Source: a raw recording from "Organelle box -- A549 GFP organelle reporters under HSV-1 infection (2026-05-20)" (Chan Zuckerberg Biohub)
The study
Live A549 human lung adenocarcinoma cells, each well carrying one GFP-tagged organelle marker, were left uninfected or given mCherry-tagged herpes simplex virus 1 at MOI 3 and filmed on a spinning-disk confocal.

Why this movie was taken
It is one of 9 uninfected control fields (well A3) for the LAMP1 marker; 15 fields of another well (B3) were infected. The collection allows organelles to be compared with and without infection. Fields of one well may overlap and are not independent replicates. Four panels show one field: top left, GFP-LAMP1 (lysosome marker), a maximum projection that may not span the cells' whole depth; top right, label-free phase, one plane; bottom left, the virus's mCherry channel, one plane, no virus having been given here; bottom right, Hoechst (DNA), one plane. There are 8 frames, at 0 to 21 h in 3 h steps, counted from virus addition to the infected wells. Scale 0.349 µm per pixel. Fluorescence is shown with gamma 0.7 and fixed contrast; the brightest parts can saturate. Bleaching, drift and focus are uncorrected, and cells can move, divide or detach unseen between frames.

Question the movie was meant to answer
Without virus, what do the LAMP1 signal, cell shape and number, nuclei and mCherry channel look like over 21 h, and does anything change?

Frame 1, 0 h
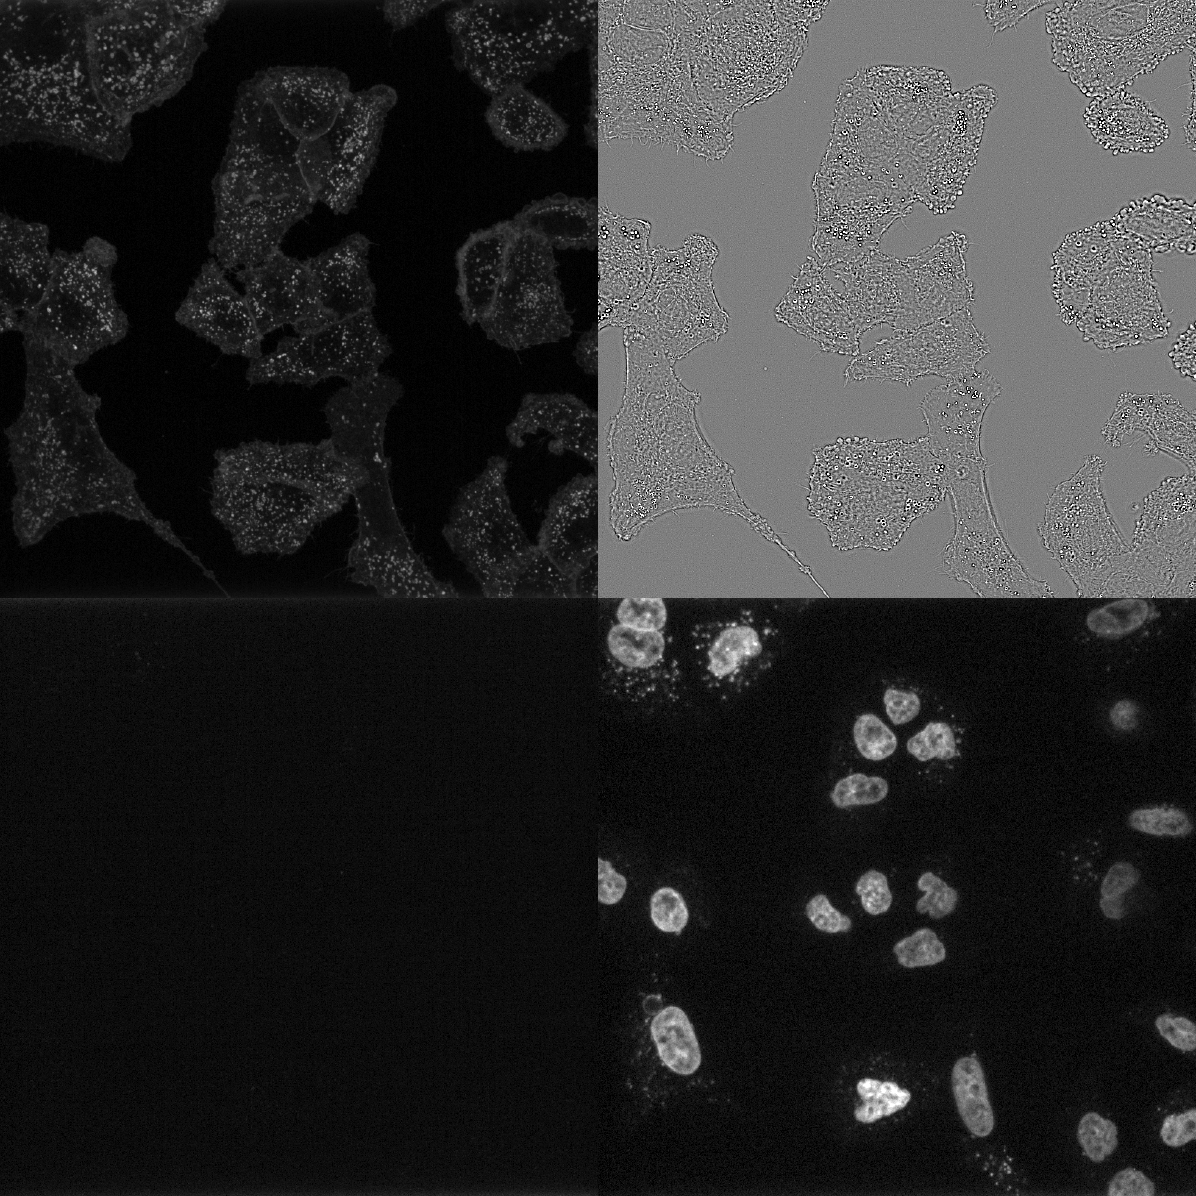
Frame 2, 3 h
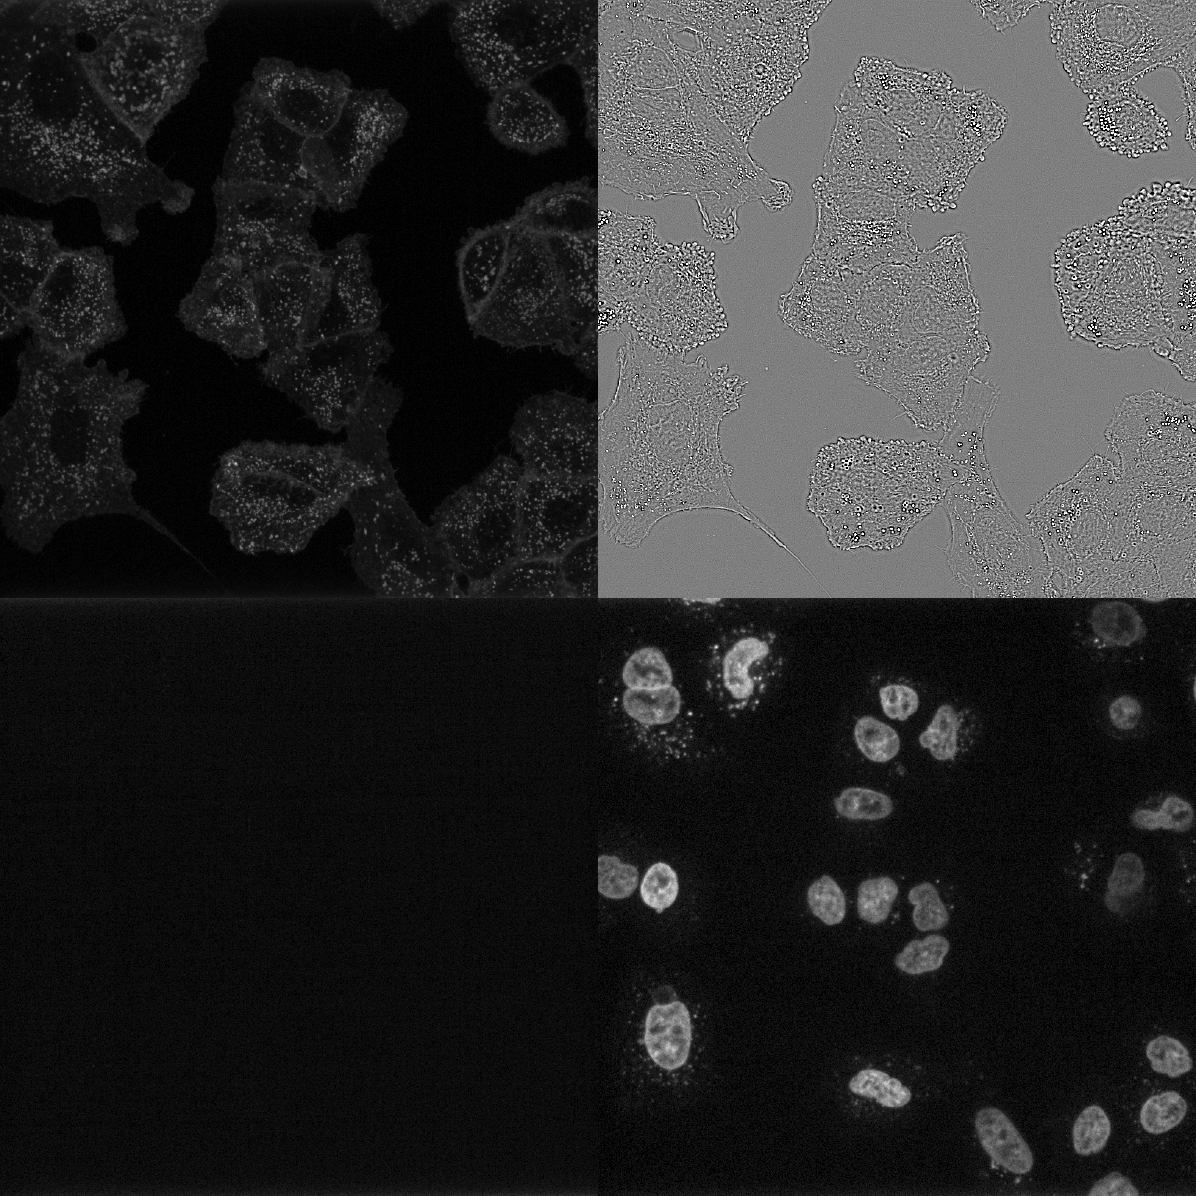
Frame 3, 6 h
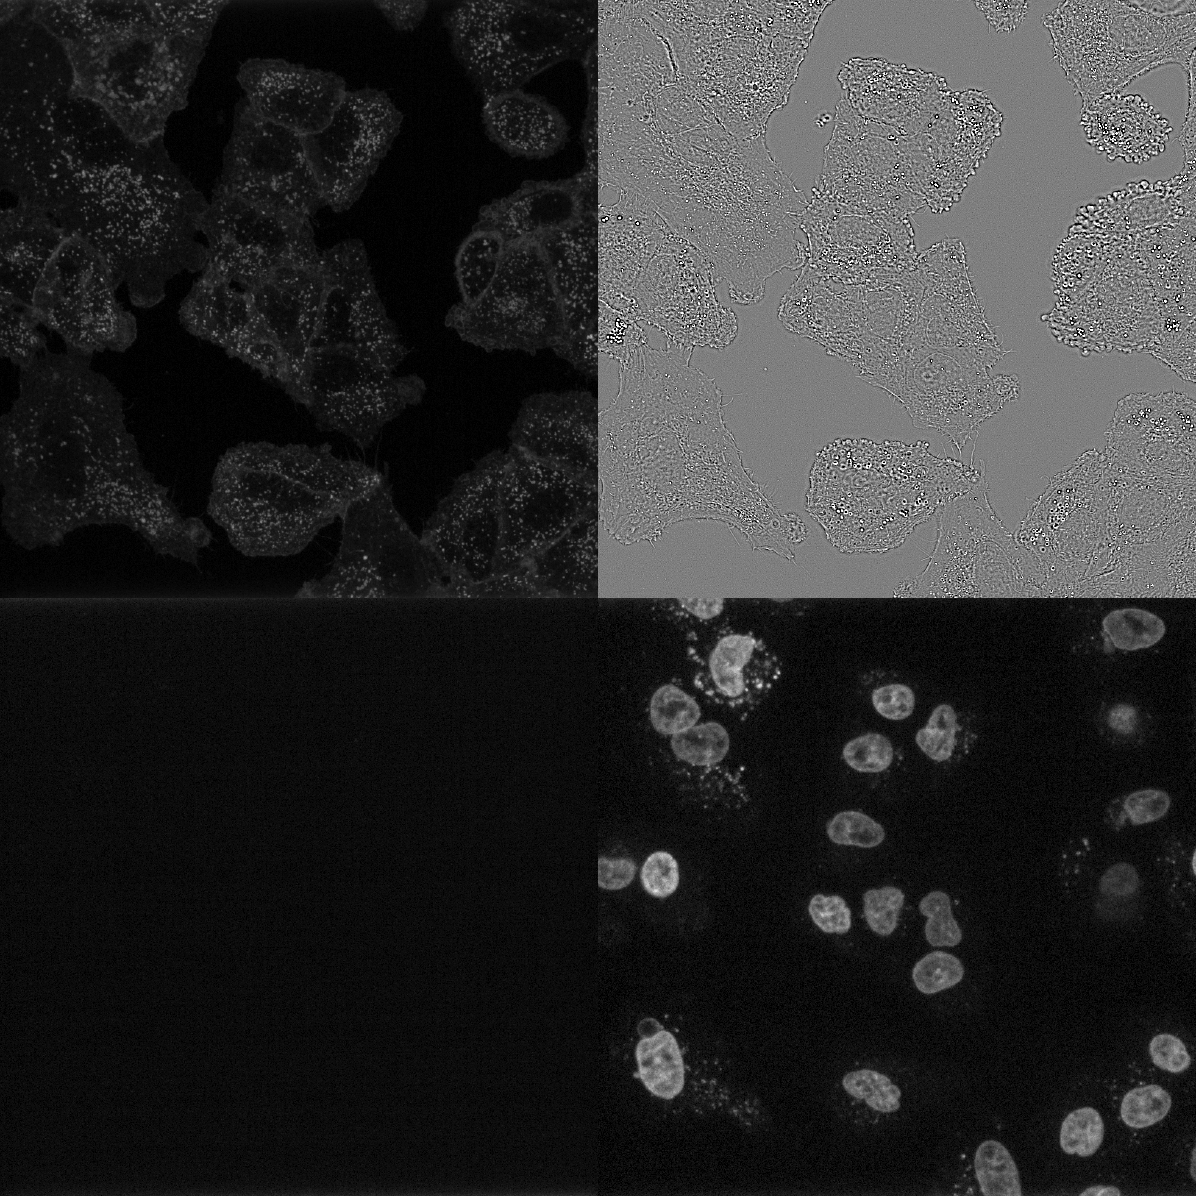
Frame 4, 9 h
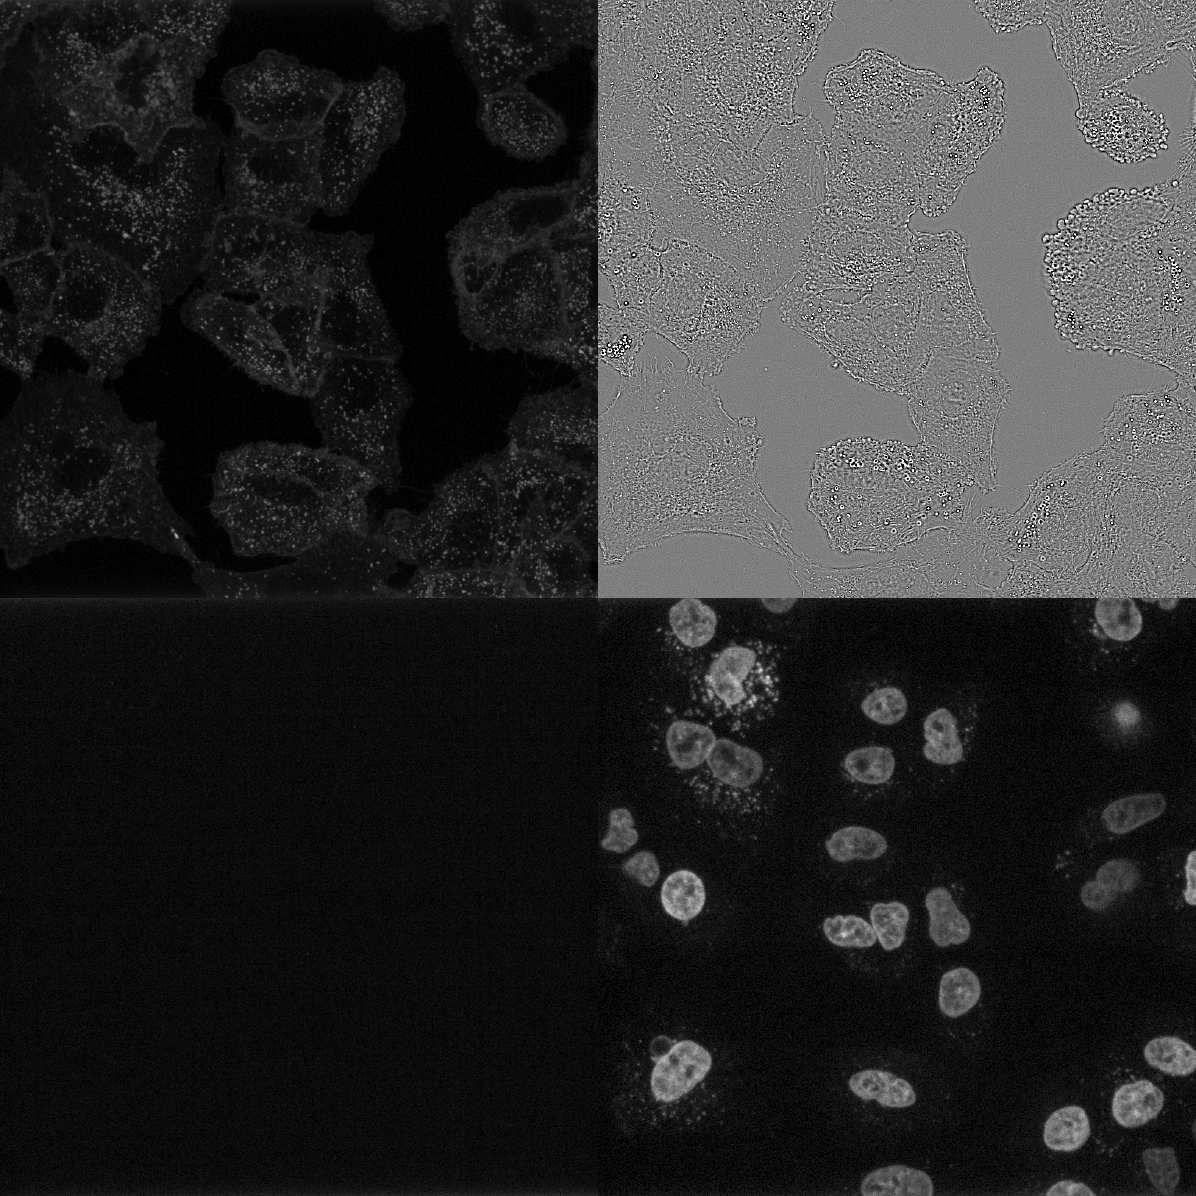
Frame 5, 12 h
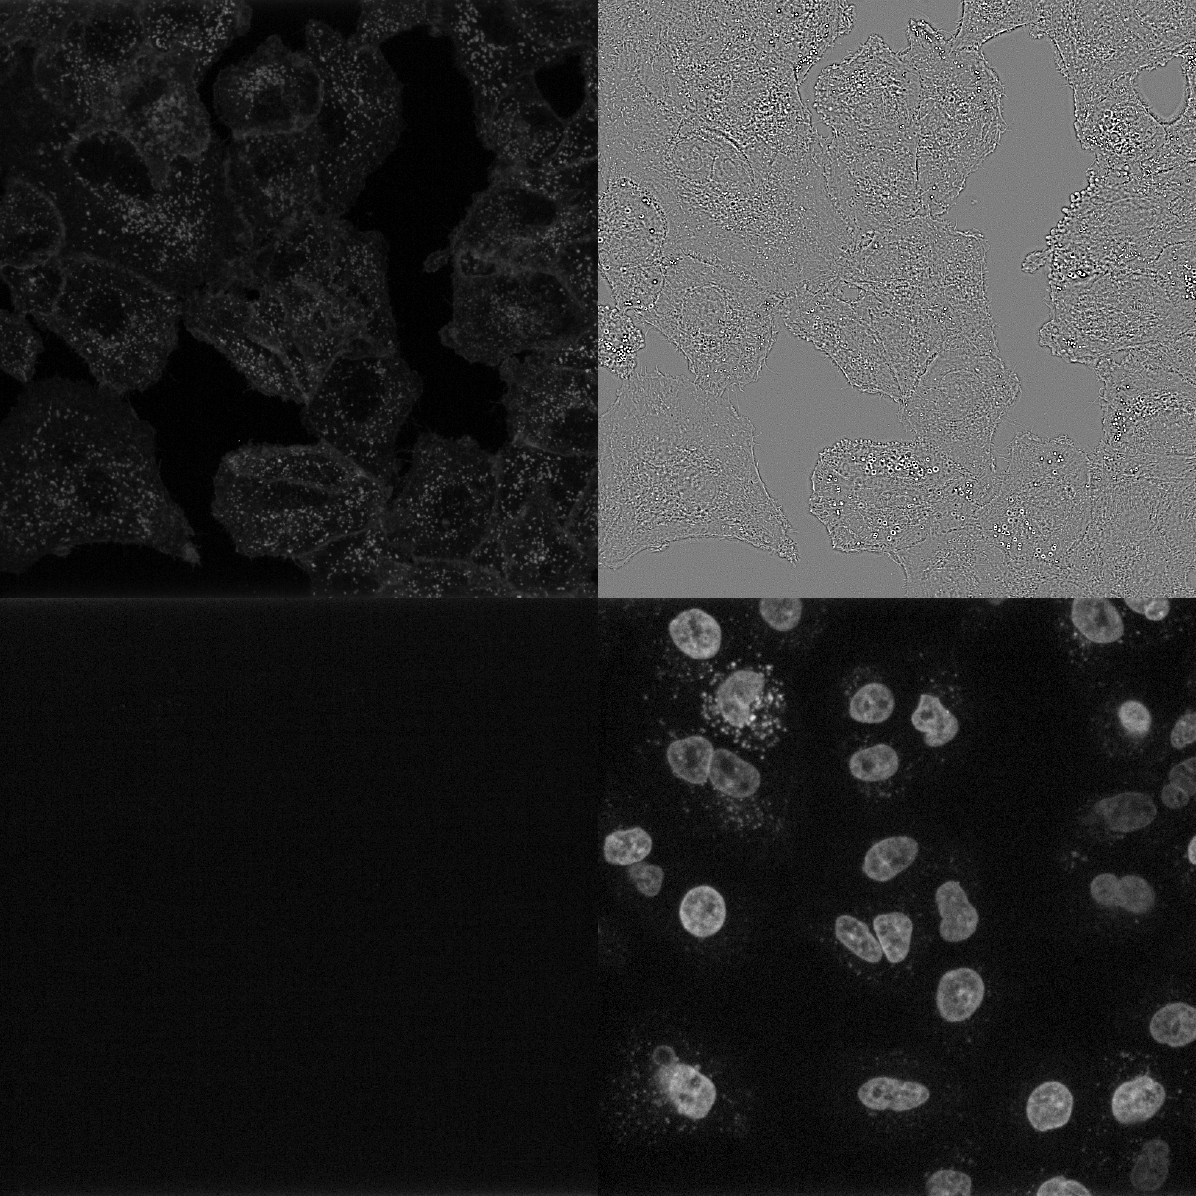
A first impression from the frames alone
Divisions are absent for about 12 h and then come as a burst. Seen: no clear mitosis is seen from 0 to 12 h, with any nuclear additions attributable to arrivals. One clear and at least four likely divisions appear by 15 h, and more at 18 and 21 h. Inference: visible nuclei went from about 24 to about 50. If steady exponential division explained this, roughly eight divisions would be expected in the first 9 h, so none is surprising even allowing for immigration. The cells may have been partly synchronised by plating, medium change, mock handling or Hoechst loading and first exposure. This matters because infected wells would meet the virus while cells were in a shared cycle phase.

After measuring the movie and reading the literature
Twelve hours without divisions in one field only
In one patch of uninfected lung cancer cells no clear division was seen for 12 hours and then about 12 occurred, but all three other patches examined from the same well divided during those 12 hours, so the silence is local and its cause is untested.

Cells in a growing culture are normally spread around the division cycle, so some should divide in every few hours. The first reader saw a field where none clearly did for 12 h and then many did, and suggested that handling or dye had put the culture in step.

What would most strongly test this cannot be run here: there is no dye-free or dark control, no cycle reporter, no second uninfected well and no view before 0 h. The cause is therefore untested.

The gap itself is seen. In A3_8 I scored 0, 0, 0, 0, 5, 3, 4 divisions per 3 h, with one ambiguous edge pair at 9 h. Nuclei rose 26 to 32 by 12 h and to 50 by 21 h.

It is not shared. In 3 of 3 other uninfected fields of the same well, cells divide before 12 h, 21 events in all; A3_2 and A3_5 already have dividing cells at 0 h. Their pooled rate is the same before and after 12 h, 0.018 per nucleus per h. The four fields double in 21.4 h, arrivals included, like published A549 cells. A general 12 h arrest is excluded for the fields examined.

How odd is A3_8? If divisions are independent, very (P=0.0003). If sisters divide together, P=0.017, and 0.14 that one of nine fields would look so. I first favoured islands of related cells; the tests are inconclusive: clustering P=0.07, starting nuclear size P=0.13, and nuclear growth by 12 h larger (25%, P=0.028 pooled) but significant against only one of three fields.

A weaker shared rhythm remains possible. The other three fields sum to 3, 3, 11, 4, 16, 4, 4 divisions, uneven if independent (P=0.0006) but not clearly if paired (P=0.054). A3_5 peaks at 6-9 h rather than 12-15 h, A3_2 alone is not uneven, and nuclear growth peaks at different times in different fields.

Could imaging have produced it? Three-hour sampling and a single Hoechst plane can hide mitotic figures and edges let cells in, but daughters should persist and the same scoring finds early divisions elsewhere. The maximum projection affects only GFP. The display gamma does not create or hide pairs. Scoring was unblinded.

Nearest known work is PMC4964947, which counted A549 and BEAS-2B divisions and found unplanned partial synchrony in BEAS-2B, with sparse divisions for about 10 h. What is left as new is one silent A549 field of four. The practical point is ordinary: pool fields and match density before comparing division with infection.

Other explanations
1. Well-wide 12 h silence by strong synchrony: 3%. Contradicted by 3 of 3 other fields, 21 early divisions.
2. Weak well-wide synchrony (lull at 0-6 h, more at 6-9 and 12-15 h) contributing to the pattern: 35%. For: three other fields sum to 3,3,11,4,16,4,4, P=0.0006, P<=0.011 when any one is dropped, and robust to random +/-1 errors. Against: P=0.054 if divisions come in sister pairs and 0.09-0.21 then dropping one field; A3_2 alone is not uneven (P=0.23); A3_5 peaks at 6-9 h; nuclear growth peaks at different intervals in the four fields (15-18 h in A3_8, 6-9 h in A3_6 and A3_5, 12-15 h in A3_2). It also cannot by itself give the zero in A3_8, since 51% of divisions would still be expected before 12 h (P=0.0002).
3. Hoechst/light arrest then release: 4%. Mitoses occur from 0 h and continue; no dye-free or dark control exists here.
4. Missed divisions (3 h gaps, one plane, edge traffic) as main cause: 10%. Daughters should persist, and nuclei only rose 26 to 32 in 12 h.
Overlap of fields: unlikely; best high-pass edge match 0.48 against 0.95-0.99 for a noisy self-match, an easier control than a real overlap.

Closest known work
PMC4964947 (opened) is nearest: division events counted per field in A549 and BEAS-2B. Same: A549; A549 intermitotic time 21.1 h; divisions fit a nonhomogeneous Poisson process; unplanned partial synchrony 'inherent to the cell culture process' leaves sparse divisions for about 10 h in BEAS-2B. Differs: bright field, no dye, 15 min sampling, synchrony reported for BEAS-2B and not shown for A549. Left as new: only that one Hoechst-stained A549 field of four showed a 12 h gap.
PMC7018508 (passages read): cycle lengths correlate among relatives to second cousins, in neuroblastoma and mouse ES cells; makes grouped divisions plausible, does not show them here.
PMC11468280 (passages read): Hoechst slows ARPE-19 proliferation above a low dose; no synchrony claim.
PMC5962532 (abstract only): SiR-Hoechst impairs mitotic entry; a different dye.

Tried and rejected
Small-bright-object mitosis detector: noisy and missed obvious late pairs in A3_8. Nuclear number as a division count: confounded by arrivals (GFP cover 0.51 to 0.84). Integrated Hoechst as DNA content: not attempted (single plane, gamma, fading). Unfiltered edge matching for overlap: ambiguous, up to 0.79, replaced by high-pass matching. Clonal islands as a demonstrated cause: withdrawn, clustering P=0.07 and starting nuclear size P=0.13. Two definite well-wide waves: withdrawn, P=0.054 with paired divisions. Infected fields: not scored for division.

